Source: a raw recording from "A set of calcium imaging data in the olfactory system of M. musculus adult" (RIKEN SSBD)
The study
In vivo two-photon GCaMP imaging at several levels of the adult mouse olfactory system, comparing activity during nasal airflow and during odors at several dilutions. This is one recording of many; the collection includes mixtures containing acetophenone or guaiacol at different dilutions, and blank trials.

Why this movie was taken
It is one trial of a concentration series in a living, tracheotomized mouse (Mouse2 in the file name). Odor: mixture containing acetophenone, 1:900 (inferred from the file label; proportions unknown). GCaMP3 reports calcium in olfactory bulb mitral/tufted cells (dendrites in glomeruli, inferred). Artificial sniffing, one cycle per 0.6 s (inferred). Both panels show the same 509 x 24 µm strip, 0.66 µm per pixel. Top, gray: fluorescence, fixed contrast. Bottom: dF/F against the mean of 48-53 s, 4 µm blur; black no change, red +30%, yellow +80%, white +150% or more, blue -25%, cyan -50%. 207 frames, 0.106 s apart, each the mean of 3 scans, covering 48.0-69.8 s of a 73 s recording. Odor onset is not recorded; about 55 s is inferred from other trials. No breathing trace; no motion or bleaching correction.

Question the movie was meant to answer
Does fluorescence along the strip change during the trial, where, when and in which direction, and does it vary with the sniff cycle?

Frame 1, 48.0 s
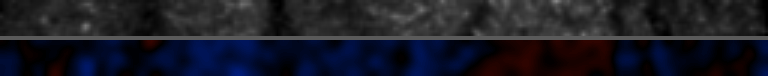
This strip crosses the glomerular layer of a living mouse's olfactory bulb, where mitral and tufted cells probably carry the GCaMP3 signal in their dendritic tufts. The textured patches, roughly 70 to 130 µm wide and parted by darker gaps, fit a row of neighbouring glomeruli. In the mouse, each glomerulus gathers axons from sensory neurons expressing one receptor type. Those axons release glutamate onto the tufts, and depolarization lets in calcium, while periglomerular and short-axon cells restrain the response. Airflow alone can also drive this circuit, since olfactory sensory neurons respond to mechanical stimuli (PMC12506969), so artificial sniffing through the tracheotomized animal's nose may impose a rhythm before any odor arrives. The trial asks which glomeruli the acetophenone mixture excites or suppresses, and whether they follow the 0.6 s cycle.

The bulb is now in its pre-odor state, and calcium sits close to baseline. The second and third patches lie slightly below their own 48–53 s mean, while the patch beyond them lies slightly above it, with the boundary falling near the dark gap. That split suggests neighbouring glomeruli fluctuate separately, perhaps at different sniff phases, but one frame cannot separate this from slow drift, tissue movement or noise.

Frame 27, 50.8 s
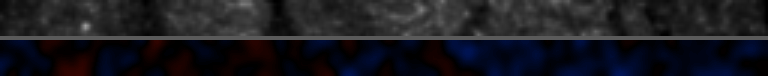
Airflow already paces the glomeruli before any odor arrives. Tuft calcium in the second glomerulus crests near 48.2, 48.8, 49.4, 50.0 and 50.6 s, about one artificial sniff apart, rising 5–10% above its mean and falling as far below it. The first, fourth and fifth glomeruli keep the same 0.6 s beat, so the nearly strip-wide rises at 49.4 and 50.0 s and the falls between them are one shared rhythm rather than slow drift. Mechanosensitive receptor neurons excited by each inhalation are the likely drive, with periglomerular inhibition perhaps shaping each dip.

The phases differ slightly. The fourth and fifth crest about 0.1 s before the second, which is why signs often change near the dark gaps. The third glomerulus barely joins, with only small, irregular swings, so its receptor neurons may be insensitive to airflow. A non-pulsing patch between pulsing neighbours also argues against tissue movement or changing illumination as the common cause. No lasting response appears.

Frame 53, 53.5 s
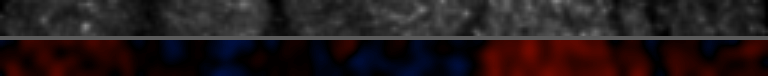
Sniff-paced input continues in the pre-odor bulb, strongest in the fourth glomerulus and nearly absent from the third. The fourth's tuft calcium crests at 51.7, 52.3, 52.9 and 53.5 s, one artificial sniff apart, with the first and last of these highest at about 9% and dips slightly below baseline between them. The varying crest height could reflect small changes in airflow, receptor-neuron drive or local inhibition from one sniff to the next. The third stays at or just below its mean at 53.5 s, and the rise begins abruptly at the dark gap between them, so a shared receptor-neuron input to the fourth explains it better than tissue movement.

The second glomerulus follows the same cycle about 0.1 s later. It dips to about −7 to −9% at 52.2, 52.7 and 53.4 s, and its crests between these barely pass baseline, lower than earlier. The first and fifth are also raised at 53.5 s, so the glomeruli share one airflow rhythm at slightly different phases. With odor expected near 55 s, none of this is likely to be an odor response.

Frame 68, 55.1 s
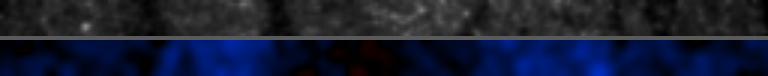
The glomeruli keep their airflow rhythm while the second and fourth settle lower, and no excitatory odor response has appeared. The fourth's tuft calcium falls to about −8% at 54.5 s and −10% at 55.1 s, and its crests at 54.1 and 54.8 s barely reach baseline. The second dips at 53.9, 54.6 and 55.1 s, about one sniff apart, reaching roughly −10%. The first and fifth dip at nearly the same times, so the troughs are shared by all the airflow-driven glomeruli. The third mostly holds near its mean, apart from a brief rise of about 5% near 54.2 s.

Tuft calcium falling between inhalations explains the rhythm, with periglomerular inhibition possibly deepening the troughs. The gradual sag of the second and fourth could come from slightly weaker receptor-neuron drive or a change in local inhibition. Because it begins before the expected onset, odor-evoked suppression is not yet supported.

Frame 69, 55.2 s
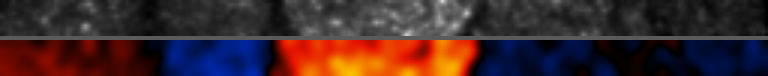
The third glomerulus switches on: calcium in its mitral and tufted dendrites jumps from baseline to roughly 40–70% above it within about 0.1 s. This far exceeds any earlier excursion noted here and comes near the expected onset, so it is probably the first odor response. The rise fills the glomerulus and stops at the dark gaps on both sides, as expected if receptor neurons of one type fire nearly together and release glutamate across the whole tuft field. Its raw fluorescence brightens too while its neighbours do not to the same degree, which makes tissue movement an unlikely cause.

The first glomerulus rises to about 10%, just above its highest pre-odor crest of about 7%, so a weaker response is likely beginning, though one frame leaves it uncertain. The second stays low and the fourth moves partway back toward baseline. Because both were already low, lateral inhibition from the active glomerulus is not needed to explain them. Whether the third follows each sniff remains to be seen.

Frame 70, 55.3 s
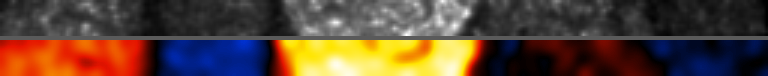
The first glomerulus now joins the third, so the mixture is probably driving at least two receptor channels. Calcium in the first glomerulus's mitral and tufted tufts climbs from its modest rise to about 30–50% above baseline, well beyond its pre-odor fluctuations, which settles the doubt I left at 55.2 s. The third keeps climbing, to roughly 80–130%, though a small area inside it lags, perhaps because its dendrites receive less input or hold different resting fluorescence.

The first seems to trail the third by about one frame. Weaker receptor binding could make its sensory neurons fire later and less, but a smaller response starting at the same moment would also look late. GCaMP3 is slow enough that the continued rise may partly be the indicator catching up with one sniff's burst.

The second glomerulus stays low between two active neighbours. It was low before they rose, so it may be in a sniff trough, with lateral inhibition possibly prolonging it. The fourth barely exceeds baseline, no more than before the odor.

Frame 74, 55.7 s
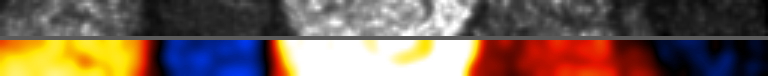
The odor response now grows in a second step, and a third glomerulus begins to join. In the third and first glomeruli, tuft calcium holds nearly level from 55.3 to 55.5 s. The third then climbs at 55.6 s to over 150% across most of its area by 55.7 s, and the first reaches about 60–80%. Pausing and then climbing suggests a second burst of receptor-neuron input, probably the next sniff, with slow GCaMP3 decay bridging the gap. The steps are only about 0.4 s apart, so odor may have first arrived partway through an inhalation. Again the third leads by about a frame.

The fourth glomerulus jumps only at 55.7 s, to roughly 25–40%, perhaps because its receptors bind the mixture weakly; one frame cannot show that it lasts.

The second has stayed low for about 0.6 s, a full cycle, so a simple sniff trough, favored earlier, now fits poorly. Lateral inhibition or reduced receptor input could sustain it.

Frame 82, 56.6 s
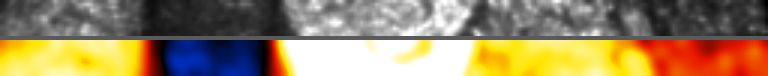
The odor response now recruits a fifth glomerulus and begins to pulse at about the sniff rate. The fourth confirms its late start, climbing until 56.0 s. The fifth moves from slightly low to about 25% above baseline between 55.8 and 56.0 s. All four active glomeruli sag by 56.1–56.3 s, then rise again by 56.5–56.6 s, leaving the fourth near 80–100% and the fifth near 40%.

Peaks roughly 0.6–0.7 s apart fit receptor-neuron volleys on successive sniffs, with calcium decaying incompletely between them and building in the late joiners. The first glomerulus crests near 55.8 and 56.5 s, while the fourth and fifth crest slightly later, perhaps because weaker receptor activation takes longer to reach spike threshold.

The second glomerulus stays below baseline but is slightly less low when its neighbours crest. Inhibition tracking each neighbouring burst should do the opposite, so more sustained inhibition or reduced input fits better, although out-of-focus fluorescence from active tissue could mask a dip.

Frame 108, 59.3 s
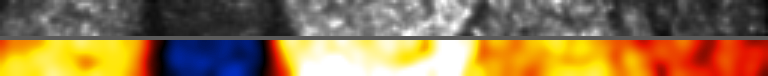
The glomeruli have moved from recruitment to a sustained response that pulses on every sniff. No new patch joins, and the four active tufts never return to baseline, as expected if each inhalation renews receptor-neuron input before the GCaMP3 signal decays. The fourth's tuft calcium crests near 57.1, 57.7, 58.4 and 58.9 s at a steady 100% or so, falling to 60–70% between. The first's crests slip from about 110% to 97%, and the third's raw fluorescence peaks decline slightly, so mild adaptation is beginning in some receptor channels but not others.

The glomeruli divide the sniff cycle in order: the first crests earliest, then the third and fourth within about 0.1 s, and the fifth roughly a quarter of a second after the first, so it peaks near 57.9 s as the first approaches its trough. Slower or weaker input to the fifth would fit.

The second stays suppressed yet still pulses, from about −16% in troughs to −10% at 57.1 s and −2% at 59.0 s. Its crests come about 0.1 s after its neighbours', so their out-of-focus light alone is unlikely to produce them. A weakened airflow rhythm probably continues on a lowered baseline.

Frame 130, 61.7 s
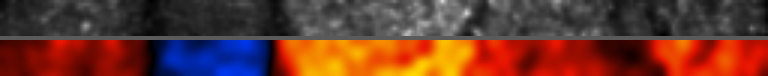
The odor response collapses at the end of this interval, probably because odor has left the nose and receptor neurons have stopped driving the tufts. Until about 61.0 s the glomeruli kept pulsing once per sniff: the first fell to troughs near 59.7, 60.4 and 61.0 s, with the fourth about 0.1 s later. The first's crests weakened to about 85% by 60.6 s and the fifth's to about 40%, while the fourth's stayed near 100%, so adaptation was mild and uneven. The next crest, at 61.2 s, was already reduced in the first and third and missing in the fourth, and calcium then fell steeply.

By 61.7 s the third has dropped from well above 100% to about 50–65%, and the first and fourth to roughly 15–25%, well below their earlier troughs. GCaMP3 calcium is clearing without a renewing volley. The fifth behaves differently, cresting again at 61.5 s at about 40%, so its receptor neurons were still being driven; this argues against strip-wide defocus.

The second sinks to about −16% as its neighbours fall. Loss of their out-of-focus light may unmask its dip, while persistent inhibition or reduced input keeps it low; inhibition tied instantly to neighbouring activity should have eased.

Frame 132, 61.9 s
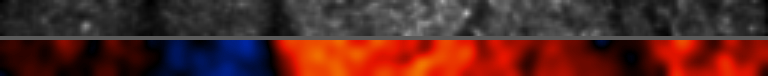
The first, third and fourth glomeruli keep losing tuft calcium with no new volley, as expected if their receptor neurons have stopped firing and the cells are pumping calcium out while GCaMP3 releases it. The third slips smoothly from about 57% to 38% above baseline. The first falls proportionally faster, from about 16% to 5%, with small areas already at baseline. The fourth declines only from about 22% to 17%. This uneven clearance probably reflects different times of last input, or residual firing in the slower glomeruli; inhibition could also be hastening the first's fall. The fifth drops from about 33% to 23%, by about as much as it fell between the sniffs just before, so this may be only a trough in its rhythm.

The second glomerulus turns around, easing from about −16% to −8%, mainly by 61.9 s. It brightens while both neighbours dim, so their stray light cannot produce this upturn. Returning airflow-driven input would fit, as would inhibition that outlasts its neighbours' activity and then wanes. Its suppression has fluctuated at the sniff rate before, so one partial rise over 0.2 s does not yet show lasting recovery.

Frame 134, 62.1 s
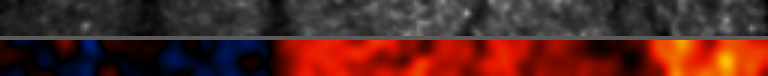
The fifth glomerulus receives another sniff-paced volley while its neighbours grow quiet. Its tuft calcium climbs from about 23% to 42% above baseline in 0.2 s, higher in places, and its raw fluorescence brightens too. A rise this fast and this local needs fresh drive, not slow clearance. It follows the glomerulus's last crest, at 61.5 s, by about one 0.6 s cycle and is just as tall, so the fifth has continued pulsing through the collapse of the main response. Receptor neurons that still hold odor are the likeliest drive. An offset response, with the tufts released from their neighbours' lateral inhibition, fits less well because the beat shows no pause.

The first glomerulus decays to a patchy baseline and the third to roughly 25–30%, while the fourth holds near 19%. The second reaches just below baseline, about one sniff after its weak crests resumed their usual timing, which suits airflow-paced input rising again as its suppression eases.

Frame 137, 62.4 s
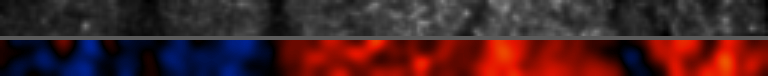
The second glomerulus dips again, swinging at the sniff rate as the odor response fades. Its tuft calcium falls from just below baseline to about −10% by 62.3 s, then partly recovers by 62.4 s. This trough comes about 0.6 s, one sniff cycle, after the deep one at 61.7 s, and resembles the spacing of its pre-odor dips. Airflow-paced input, with inhibition perhaps deepening each trough, is probably strengthening as suppression lifts. Inhibition tied simply to its neighbours' activity fits poorly, since the first glomerulus is at or slightly below baseline and the third is waning, to about 15–20%.

The fifth glomerulus holds its crest until 62.2 s and falls to about 24% by 62.4 s. That is no deeper than its previous trough at 61.9 s, so this looks like the interval between two sniffs rather than the end of its drive. The fourth stops decaying and edges up to about 20%, perhaps from weak residual input, though the change is too small to call a new volley.

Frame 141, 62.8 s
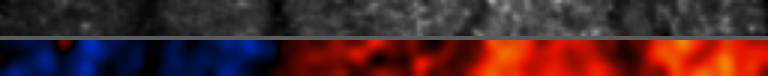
The fifth glomerulus fires again, and the fourth now joins it, so some sniff-paced excitation outlasts the main response. The fifth's tuft calcium climbs from about 24% to 42% by 62.7 s, then eases slightly. That crest follows the last by 0.5–0.6 s and matches its height, so each sniff still delivers similar input. Repetition favors residual odor still activating these receptor neurons over a one-time offset rebound. The fourth's earlier slight upturn becomes a clear rise to about 30%, and about 45% on its side nearer the third.

The second glomerulus recovers to baseline by 62.6 s and sinks to about −7% by 62.8 s, its third trough at roughly sniff spacing, which strengthens the case for airflow-paced input.

The third keeps clearing calcium, to a patchy 10–20%, without a visible volley. The first slips to about −6% and no longer pulses, although it did so before the odor. Adapted receptor neurons or lingering inhibition could remove both its tone and its rhythm. Bleaching is unlikely, because in a blank trial of this strip the first stayed within about 1% of baseline and kept pulsing at this time.

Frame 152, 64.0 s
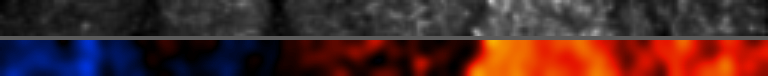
The second glomerulus recovers its full sniff rhythm while the fourth builds a delayed, pulsing afterresponse. The second's tuft calcium lies about 9% below baseline at 62.9 s, rises to about 9% above it at 63.2 s, sinks again by 63.5 s and crests once more at 63.8 s. With its recovery at 62.6 s, the crests fall about 0.6 s apart. They now pass baseline and are as large as before the odor, so the odor-period suppression has probably lifted and airflow-paced input has returned.

The fourth climbs with each sniff, to about 38% at 63.3 s and 44% at 63.9 s, losing little between, and its raw fluorescence brightens well above its pre-odor swings. Residual odor on sensitive receptor neurons could renew its drive faster than calcium clears; release from inhibition may add to it. The fifth still pulses, low at 63.0 and 63.6 s, with crests falling to 32–37%.

The third's clearance slows, leaving a patchy 5–15%, while the first sinks to about −10% without pulsing. Its brighter spot is lower than its surroundings, so a slow tissue shift of a fraction of a micrometre may exaggerate fine patterns but not the whole change.

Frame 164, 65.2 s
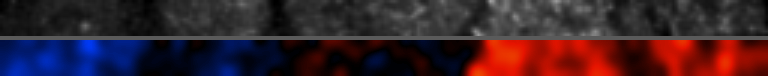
The second, fourth and fifth glomeruli all pulse with the artificial sniffs, but out of step. The second's tuft calcium crests about 8–10% above baseline at 64.4 and 64.9 s, continuing the series from 63.8 s. The fifth bottoms near 64.3 and 64.8 s and crests at 64.5 and 65.1 s, 0.1–0.2 s after the second. A shared 0.6 s period with different phases argues against strip-wide motion or stray light. Before the odor the order was the reverse, with the fourth and fifth slightly ahead of the second, so a fixed longer latency cannot explain the lag. Their receptor neurons are probably now driven by residual odor, which acts later in the sniff than airflow itself, on top of calcium that has not cleared.

The fourth crests near 43% at 64.5 s and 35% at 65.0 s, dipping to about 25–30% between and after, as its extra drive weakens. The third resumes its decline to patchy baseline by 65.2 s. The first stays about 10–12% low without a clear rhythm. Bleaching would not abolish a rhythm, so adapted receptor neurons or lingering inhibition are better explanations.

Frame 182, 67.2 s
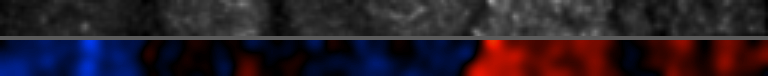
The second glomerulus follows the artificial sniffs in its strongest run so far, while the odor afterresponse fades around it. Its tuft calcium crests about 15% above baseline at 65.6, 66.2 and 66.8 s and falls back to patchy baseline about 0.3 s after each crest. These crests extend the 0.6 s series from 64.9 s, and raw fluorescence brightens with them across the glomerulus, while the third shows no matching pulse. That supports airflow-paced receptor-neuron input over tissue movement. The troughs no longer sink clearly below baseline, so its average sits slightly above the pre-odor level; rebound after suppression is possible, as is a little residual odor.

The fourth pulses too, cresting at about 36% at 65.7 and 66.3 s but only 29% at 66.9 s, with troughs slipping from about 22% to 15%. The fifth swings between crests of about 20% and troughs near 5%, so little calcium now carries over between sniffs. Both still crest about 0.1 s after the second, consistent with odor slowly clearing from their receptor neurons. The third slips just below baseline, and the first stays about 10% low with hardly any rhythm, so its cause remains open.

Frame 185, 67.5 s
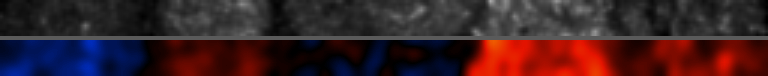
Another sniff drives the second, fourth and fifth glomeruli in turn. The second fires first, already rising at 67.3 s, cresting near 15% at 67.4 s, on its 0.6 s schedule, and easing by 67.5 s. Calcium in the fourth's mitral and tufted tufts sits in a trough of about 14% until 67.3 s, then climbs to about 27% by 67.5 s, and its raw fluorescence brightens across the patch. The fifth rises from about 4% to 14% over the same moments. A rise this quick needs new receptor-neuron input, and it comes about 0.6 s after the fourth's last crest at 66.9 s, so it is the next beat of a fading, sniff-paced afterresponse.

The fourth and fifth are still climbing as the second falls. That order preserves their lag, which a shared movement would not create. Because they led the second before the odor, residual odor acting late in the sniff, or altered local inhibition, fits better than a permanently longer input latency.

The third glomerulus stays near a patchy baseline. The first remains about 10% low, without a clear pulse.

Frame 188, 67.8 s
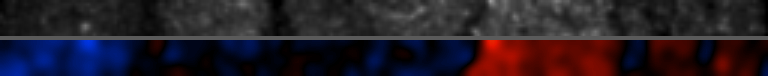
The sniff's input ends, and the glomeruli leave it in the order they joined. The second glomerulus has already lost most of its crest by 67.6 s and sits about 5% below baseline by 67.7 s, while the fourth and fifth hold through 67.6 s before falling. That lag of about 0.1 s preserves their phase difference on the way down, as expected if their receptor neurons stop firing later in the sniff. The second's dip weakens my 67.2 s view that its troughs had settled at baseline, so a raised average after suppression is less secure.

The fourth's tuft calcium drops from about 27% to 14%, staying higher beside the third, and its raw fluorescence dims too. Halving in 0.2 s matches the pace at which the first glomerulus cleared calcium after the odor ended, and GCaMP3 decay times near 0.22 s have been measured in beating heart cells (PMC4630588), so loss of receptor-neuron drive can explain the fall without tissue movement. The third also slips a little as the second dips, perhaps a trace of shared airflow input or stray light. The fifth reaches patchy baseline, suggesting little residual drive between sniffs. The first stays low and unpulsed.

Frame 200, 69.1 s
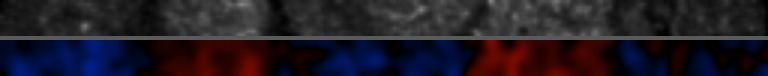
The second, fourth and fifth glomeruli follow the artificial sniffs together, while the odor afterresponse keeps shrinking. The second's tuft calcium crests about 5–10% above baseline at 68.0 and 69.1 s, with a weaker crest at 68.6 s, continuing its 0.6 s series and dipping to about −5% at 68.3 and 68.8 s. The fourth reaches about 20% at 68.0–68.1 s, falls to about 7% by 68.4 s, recovers to 16% near 68.7 s and is down to about 8% again at 69.1 s. Falls that repeat on every sniff make a chance tissue shift unlikely.

The fifth still holds at 68.2 s after the second has dropped, and at 69.1 s the second is high while the fourth and fifth are in their troughs. Those offsets fit receptor-neuron input arriving later in the sniff than the second's, probably because traces of odor still shape it. The fourth's troughs, just above baseline, suggest a little residual odor drive or uncleared calcium. The third stays slightly low. The first remains 5–9% low but begins to swing faintly with the sniffs, high near 68.1 and 68.7 s, an early sign that its lost airflow rhythm is returning.

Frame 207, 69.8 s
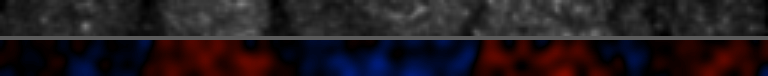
The second, fourth and fifth glomeruli complete one more sniff-paced cycle, so the bulb ends this record in a rhythm probably driven mostly by airflow. The second's tuft calcium crests near 10% above baseline at 69.2 s, falls just below baseline by 69.4 s and is high again at 69.8 s, about one 0.6 s cycle later. The fourth peaks with the fifth near 69.3 s, at about 15% and 7%, and holds through 69.4 s after the second has emptied. That repeated lag shows the pre-odor order, with these two slightly ahead, has not yet returned, so some after-effect of odor probably persists.

The fourth then drops to about 2% by 69.6 s, leaving little residual drive between sniffs. Repeating each cycle, this fall fits calcium clearance after a brief receptor-neuron volley.

The third stays slightly low and hardly pulses, as before the odor. The first swings weakly with the sniffs around −6% and reaches a patchy baseline at 69.8 s. Its returning rhythm supports gradual recovery from adaptation or inhibition, although that last rise is a single frame.

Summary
In this living mouse's olfactory bulb, the strip crosses about five glomeruli, where receptor-neuron axons excite mitral and tufted tufts and local interneurons restrain them. From 48.0 to 55.1 s, tuft calcium in the first, second, fourth and fifth rose and fell by about 5–10% every 0.6 s, almost together, probably from airflow on mechanosensitive receptor neurons; the third barely joined. At 55.2 s the third switched on, with the first rising clearly by 55.3 s, the fourth at 55.7 s and the fifth by 56.0 s, while the second sank to about −16% and pulsed more weakly. The active glomeruli pulsed once per sniff until about 61.2 s. Crests weakened mildly in the first (about 110% to 85%) and fifth but not the fourth, so adaptation was uneven. By 61.7 s the response had collapsed, probably because odor had left the nose. The third then returned to baseline. The first fell about 10% below it and lost its rhythm, which was faintly returning by 69 s. The fourth climbed again, peaking near 64 s at about 44%, and the fifth never stopped pulsing. The second's rhythm regained its pre-odor size by about 63 s, and at 69.8 s the second, fourth and fifth still pulsed modestly.

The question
The movie largely answers it. It clearly shows where and in which direction calcium changes: at 55.3 s the third and first glomeruli are strongly raised and the second is low; at 61.9 s the third, fourth and fifth remain raised; at 65.2 s the first is low while the fourth and fifth stay high. Variation with the sniff cycle is strong: the 0.6 s rhythm is present before, during and after the response, as in the second's crests at 65.6, 66.2 and 66.8 s. In-plane tissue shifts at that rate are negligible, though axial movement is untested. Without a breathing trace, true sniff phase is unknown. Odor timing is inferred, but a blank trial of the same strip shows the airflow rhythm without the response, suppression or afterresponse, and without the first's later loss.

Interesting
1. The second glomerulus is suppressed while its neighbours respond, then regains its rhythm. This could mean lateral inhibition or loss of airflow-driven receptor input; in other mouse recordings, suppressed mitral and tufted calcium nearly always accompanied reduced glutamate input (PMC8059884). I am confident of the suppression, not its cause. Imaging receptor terminals and tufts together, with and without GABA-receptor blockers, would separate them.

2. Odor changes the order within the sniff. The fourth and fifth crest just under 0.1 s before the second at first, but about 0.1 s after it following the odor; during the odor the first crests earliest and the fifth last. Fixed latency differences cannot explain a reversal, so residual odor acting later than airflow, or altered inhibition, is more likely. The order repeats over about ten cycles, though frames are 0.106 s apart. Faster imaging with recorded airflow, across concentrations, would test this.

3. After about 61.7 s, the fourth and fifth keep pulsing above baseline while the third decays and the first stays low and silent. Residual odor or release from inhibition could sustain the first pair; adaptation or inhibition could quiet the first. Bleaching is unlikely, since the first held its baseline in the blank trial. Odor measurement in the nose and receptor-terminal imaging would help.

